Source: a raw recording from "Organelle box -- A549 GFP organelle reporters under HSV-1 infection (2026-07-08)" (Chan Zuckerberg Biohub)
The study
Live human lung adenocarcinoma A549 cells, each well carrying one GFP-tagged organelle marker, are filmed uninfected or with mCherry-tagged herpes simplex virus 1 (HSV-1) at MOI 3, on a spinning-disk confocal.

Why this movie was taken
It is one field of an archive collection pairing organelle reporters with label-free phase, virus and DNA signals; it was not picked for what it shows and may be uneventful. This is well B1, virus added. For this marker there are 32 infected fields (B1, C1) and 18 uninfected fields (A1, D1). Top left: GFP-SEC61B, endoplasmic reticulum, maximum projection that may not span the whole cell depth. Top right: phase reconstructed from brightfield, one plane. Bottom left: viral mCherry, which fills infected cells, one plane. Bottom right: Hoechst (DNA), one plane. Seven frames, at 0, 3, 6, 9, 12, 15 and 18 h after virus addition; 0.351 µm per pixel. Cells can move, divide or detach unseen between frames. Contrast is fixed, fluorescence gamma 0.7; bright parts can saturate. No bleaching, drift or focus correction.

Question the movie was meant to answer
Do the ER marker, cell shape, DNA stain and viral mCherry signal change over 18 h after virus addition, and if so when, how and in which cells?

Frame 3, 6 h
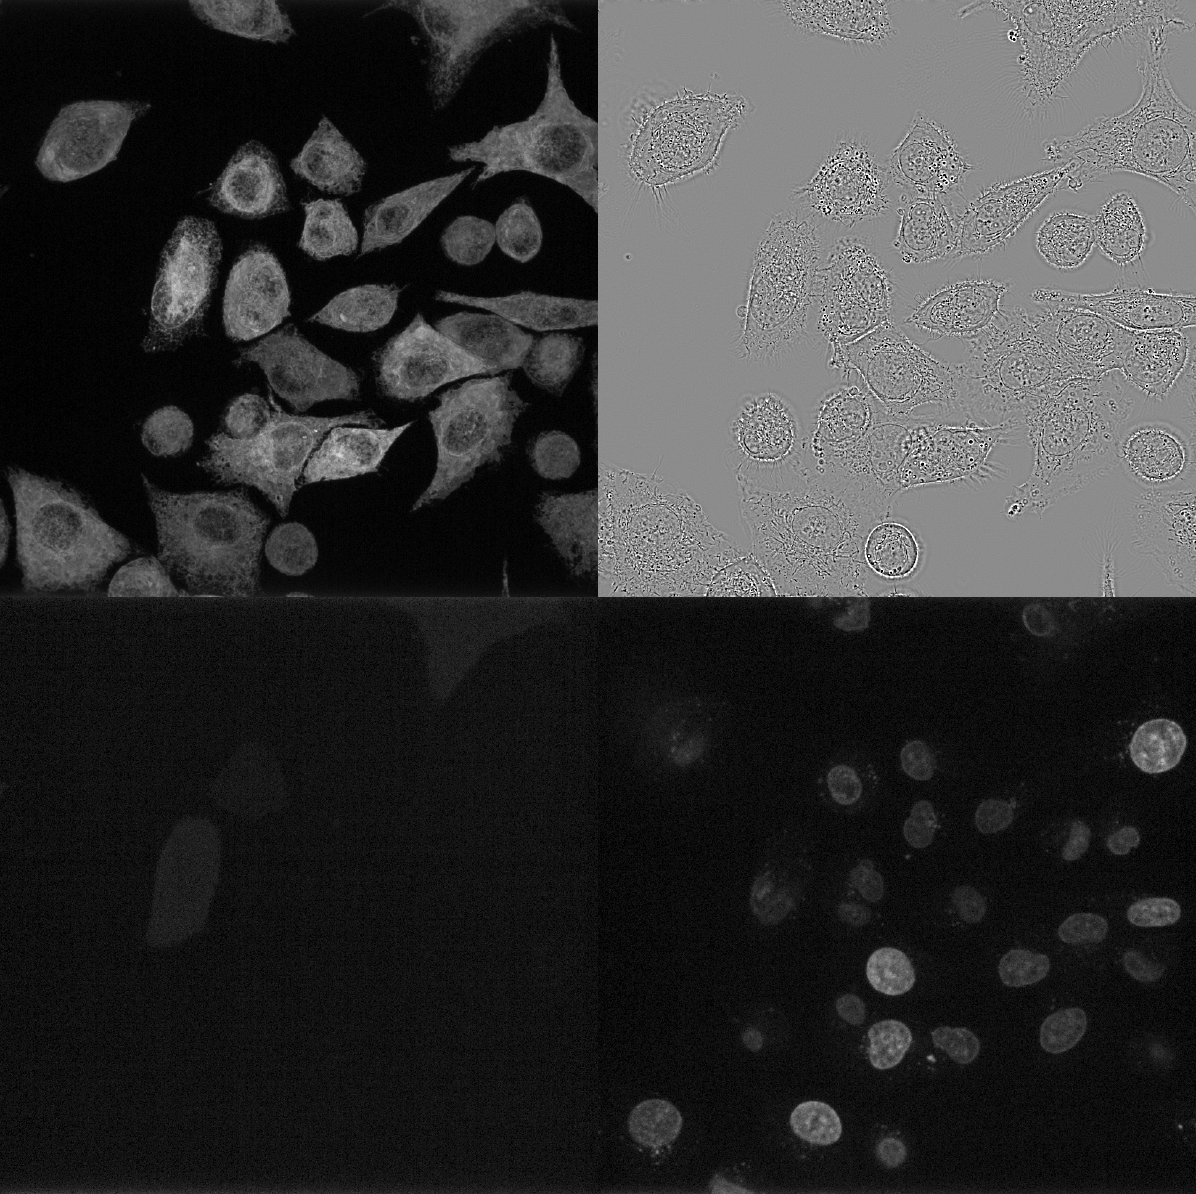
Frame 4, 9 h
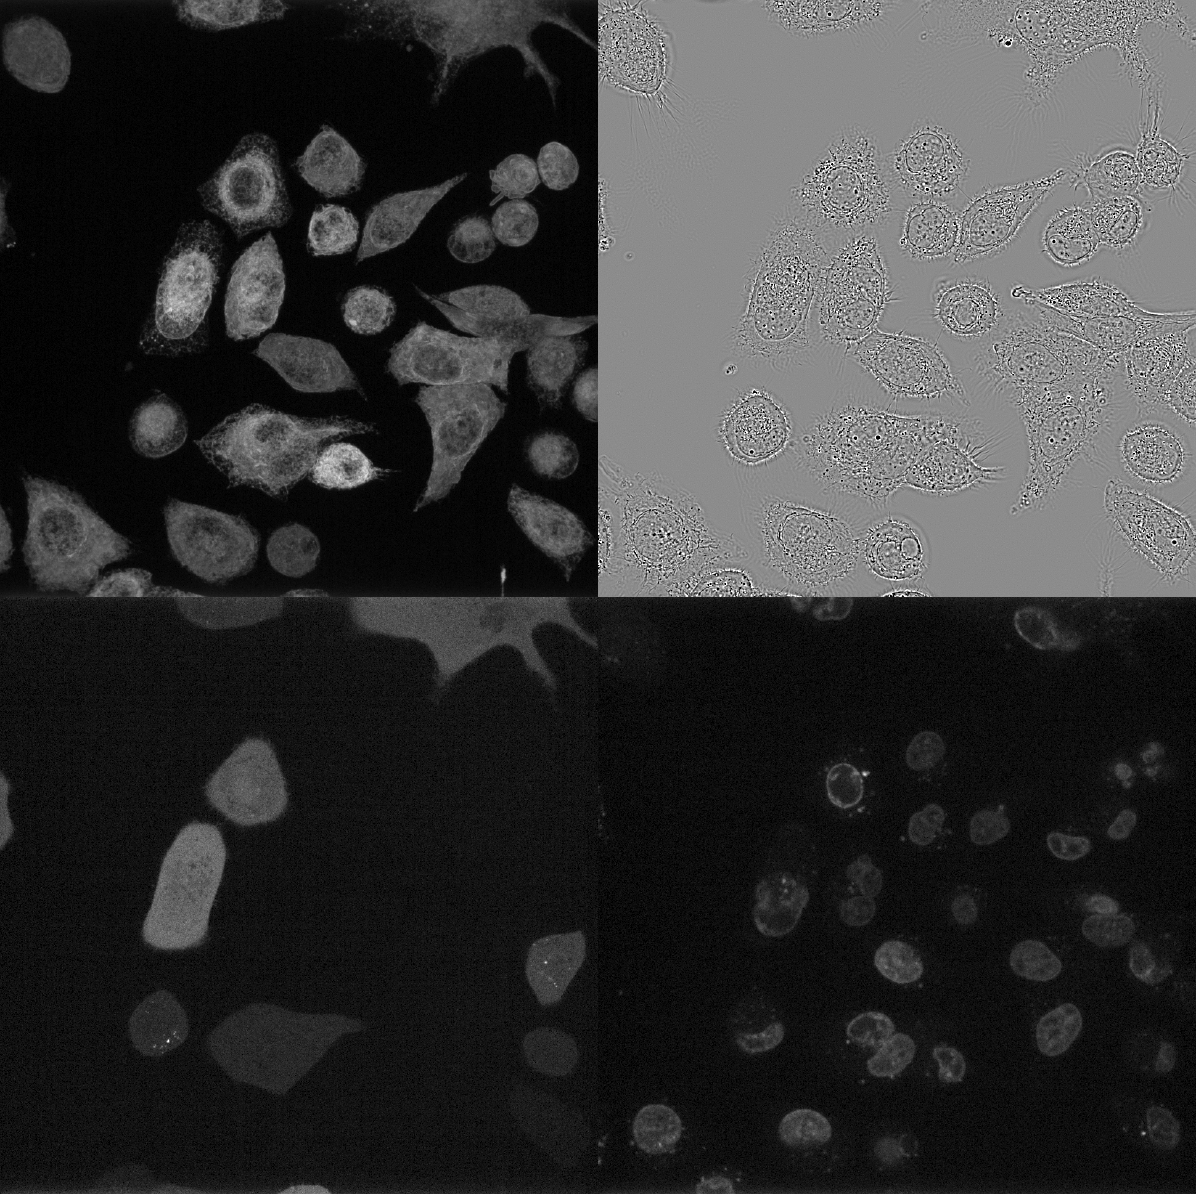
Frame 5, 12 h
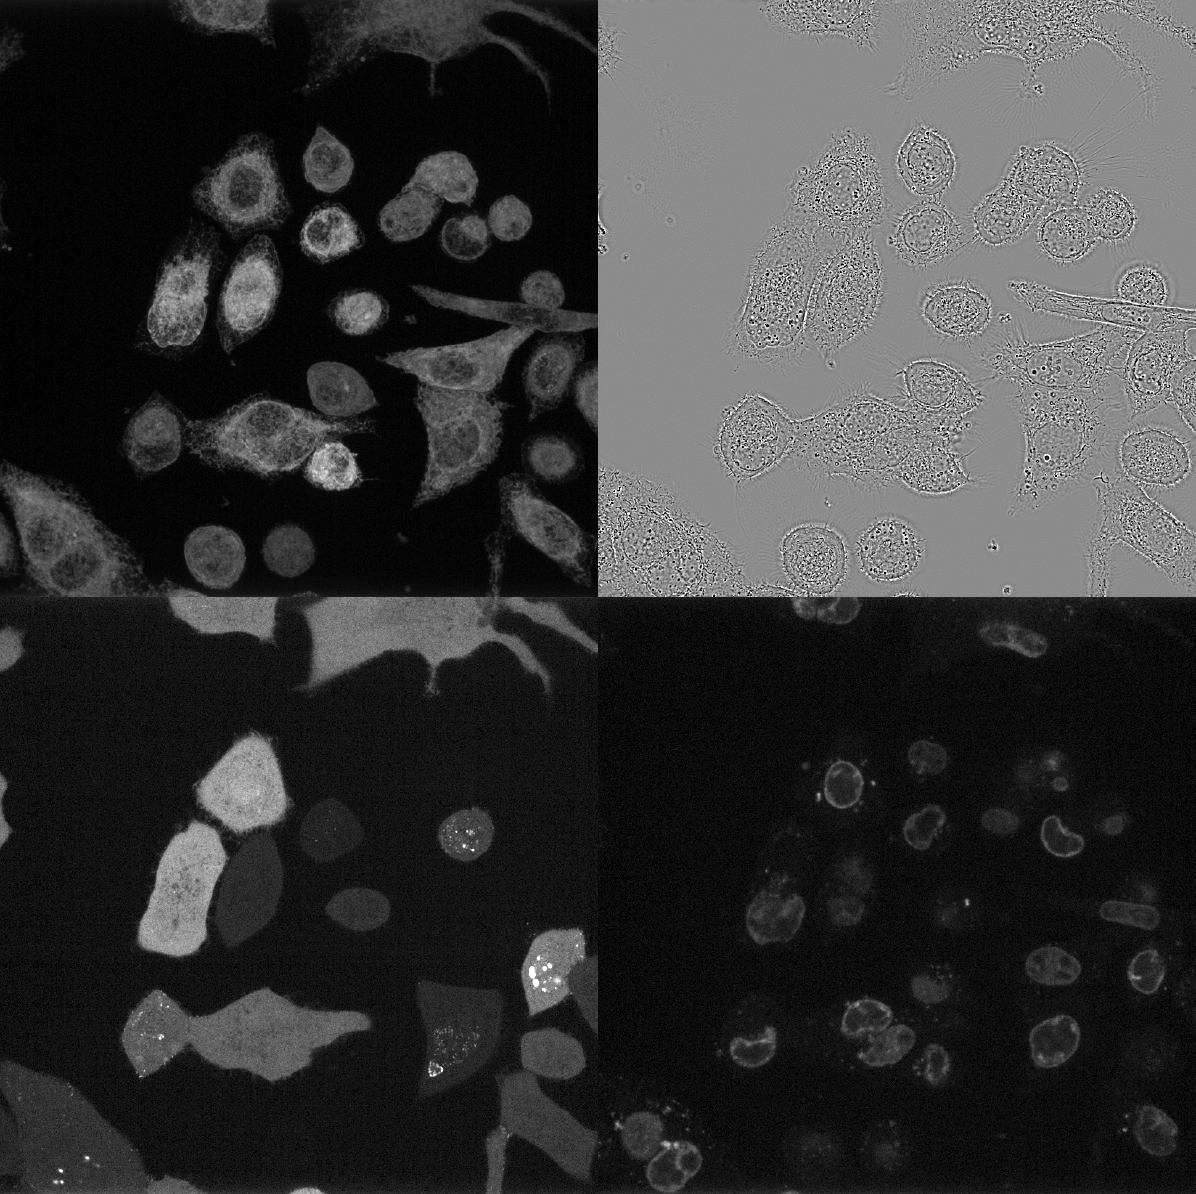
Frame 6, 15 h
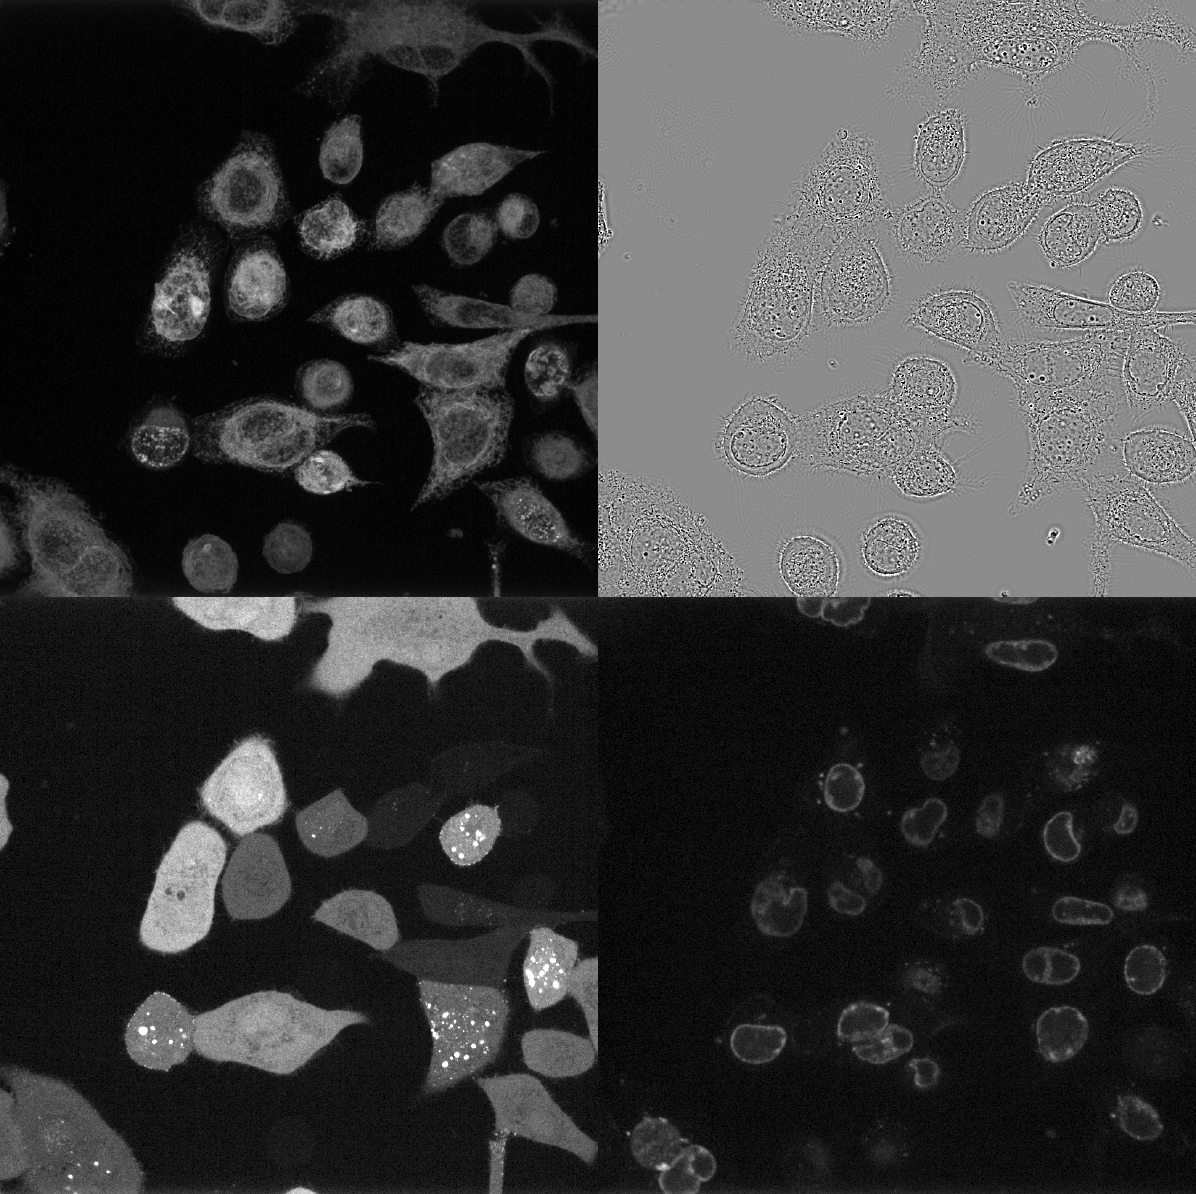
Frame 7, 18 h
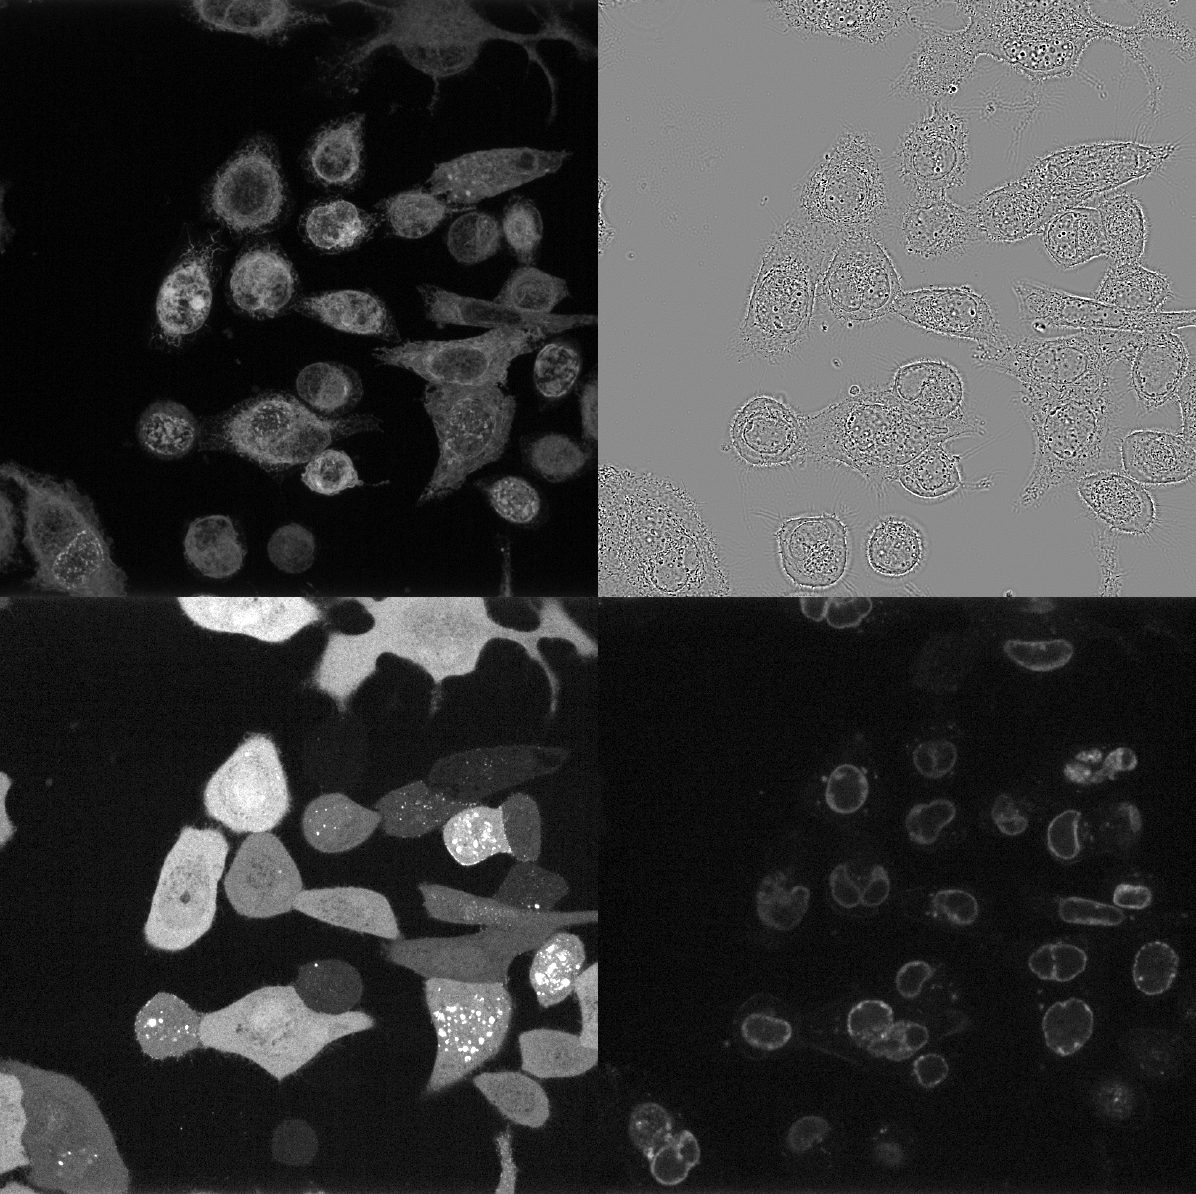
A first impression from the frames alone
Within one shared cell outline, SEC61B granules form over the nucleus with the emptier interior and largely spare its partner. Seen: at 18 h SEC61B is granular over one nucleus of each pair, the one with more displaced chromatin. Inference: two nuclei in one cytoplasm would share viral proteins and stress signals, so a one-sided ER change points to a local cause, such as nuclear-envelope remodelling or infolding tied to that nucleus's own replication compartment. Established: HSV-1 capsids bud through the nuclear envelope, which is continuous with the ER. Both pairs appeared during the movie from separate or overlapping cells, so the nuclei may have been infected at different times. Two stacked cells would weaken the argument.

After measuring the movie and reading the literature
One of two nuclei turns ER-granular
Late in herpes infection, in 4 of 16 pairs of neighbouring nuclei that seem to share a cell, bright grains of an endoplasmic-reticulum marker appear over one nucleus and largely spare the other, although what causes this and where the grains lie are untested.

HSV-1 displaces chromatin and sends capsids out through the nuclear envelope, which is continuous with the ER. Two nuclei in one cell test whether a late ER change follows the cytoplasm or the individual nucleus.

What could not be tested comes first. There is no membrane label, so one cytoplasm is inferred. The SEC61B panel is a maximum projection, so grains may lie in, on or above the nucleus. No marker dates infection per nucleus. And the proposed link to hollowing failed as a rule: in one C_1_14 pair the less hollow nucleus is the more grainy, below the granular cut but robustly (199/200 trials); several hollow nuclei have no grains; and the pooled correlation (rho 0.35) is significant in one of four fields.

What is seen is solid. At 18 h grains cover 8.8% of one nucleus and 0.7% of its partner in pair A, and 13.1% versus 2.4% in pair B. Changing outlines and thresholds leaves this in 192-197 of 200 trials. It is a frame-7 event: at 15 h A is equal and B slightly reversed. Saturation and bleed-through are excluded.

It repeats in 2 of 3 other infected fields, one per well: 19.9% versus 1.1% in C_1_0 and 17.0% versus 2.3% in B_1_3. Overall 4 of 16 infected pairs are clearly one-sided, 3 of 12 in the automatically chosen subset, and none of five uninfected pairs. All nuclei: 18/105 spotty infected, 1/70 uninfected.

B_1_3 is most informative. Two similar nuclei lay in one ER outline at 0 h; one hollowed by 9 h and was granular by 15-18 h. A, B and C_1_0 seem to follow fusion of separate cells, with mCherry then continuous. In A, B and B_1_3 hollowing came first; in C_1_0 both appeared together.

A nucleus-local cause is the best fit, at about 55%. Its competitor is not a different mechanism so much as modesty: at this prevalence independent nuclei give 28% one-sided pairs. So the data show that a shared cytoplasm does not visibly synchronise the change; they do not show active asymmetry, envelope infolding or a replication-compartment cause. Projection could misplace cytoplasmic ER onto a nucleus; grain density falls outside the nucleus in B and, less clearly, C_1_0, but not in A or B_1_3. It is unlikely to create one-sidedness, since both outlines are visible.

No paper accompanies the record. ER-protein puncta in KSHV nuclei (PMC12548478) are the nearest result opened. Left as new is the difference between nuclei of one cell, not found in the open literature searched; a relevant UL34 paper could not be opened.

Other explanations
1. Stacked or apposed cells. For: three pairs came from separate cells, frames are 3 h apart, no membrane label. Against: continuous mCherry; B_1_3 binucleate from 0 h. As the cause of all four about 10%; of at least one about 25-30%.
2. Nuclei independent, no special one-sided mechanism. At 17% spotty nuclei, chance gives 28% one-sided and 3% two-sided pairs; seen 4 of 16 and 0 of 16. Fits fully. It is compatible with nucleus-autonomous control, but the sample cannot show asymmetry beyond chance.
3. Earlier nuclear differences (cell cycle, ploidy, lamina) rather than infection age. For: A, B, C_1_0 join nuclei of different cells; pre-fusion mCherry gave no clear age difference in A (0.012 vs 0.013 at 6 h), little in C_1_0 (0.075 vs 0.058 at 9 h), and B's reading is spoiled by the edge band. Against: B_1_3 nuclei looked alike at 0 h. About 20%.
4. Cytoplasmic ER over one nucleus, placed there by projection. Only B and, less well, C_1_0 have grain fractions that fall outside the nucleus. A peaks outside (0.199 at 1.1-1.4 radii) and B_1_3 stays at 0.09-0.15 outside, so the profile does not localise them. About 20%.
5. The partner lies outside the projected depth and only looks spared. Against: its SEC61B outline is visible and both nuclei appear in the one Hoechst plane. About 5%.
6. Saturation or bleed-through: under 3%.

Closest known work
Nearest opened: PMC12548478. KSHV reactivation expands the nucleoplasmic reticulum, and the ER protein VAPA forms bright puncta and tubules through the nucleus by 96 h. Same: ER-marker puncta at a late lytic herpesvirus nucleus. Differs: KSHV, fixed cells, no comparison of two nuclei in one cell in the passages read. What is left as new: the nucleus-by-nucleus difference in a live, apparently shared HSV-1 cytoplasm.
PMC6406291 (opened): HSV-1 infection concentrates ER protein VAPB at the nuclear envelope; no one-sided pairs in passages read.
PMC8412291 (opened): the HSV-2 egress complex deforms the envelope inward or outward depending on pUs3; a lead for mechanism only.
PMC6681629 (opened): folds and invaginations of nuclear membranes with Us3-deleted HSV-1, by EM.
PMC9262197 (opened): organelle remodelling and nuclear bulges in HSV-1; cites ER condensation round the nucleus.
PMC5446647 (tried, not in the open collection): UL34 and ER architecture in HSV-1; could hold a similar image.
PMC5378911 (not opened): HSV-1 chromatin marginalisation, per its abstract.

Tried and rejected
A granularity cut of SD/mean >0.15 did not separate infected from uninfected; bright-grain area fraction did at 18 h, but uninfected fields still give 1-2 spotty nuclei per frame. Dim cells inflate the fraction (C_1_14 pair 0.074/0.076 by hand), so these were not called granular. mCherry bright bodies lie over the granular nucleus in B and C_1_0, not in A or B_1_3, and do not coincide with ER grains. mCherry level did not significantly predict grains in any field. Hollowing as a predictor: rejected as a rule (see best_explanation). Infection age from pre-fusion mCherry: inconclusive. Radial grain profile: does not localise grains in A or B_1_3.

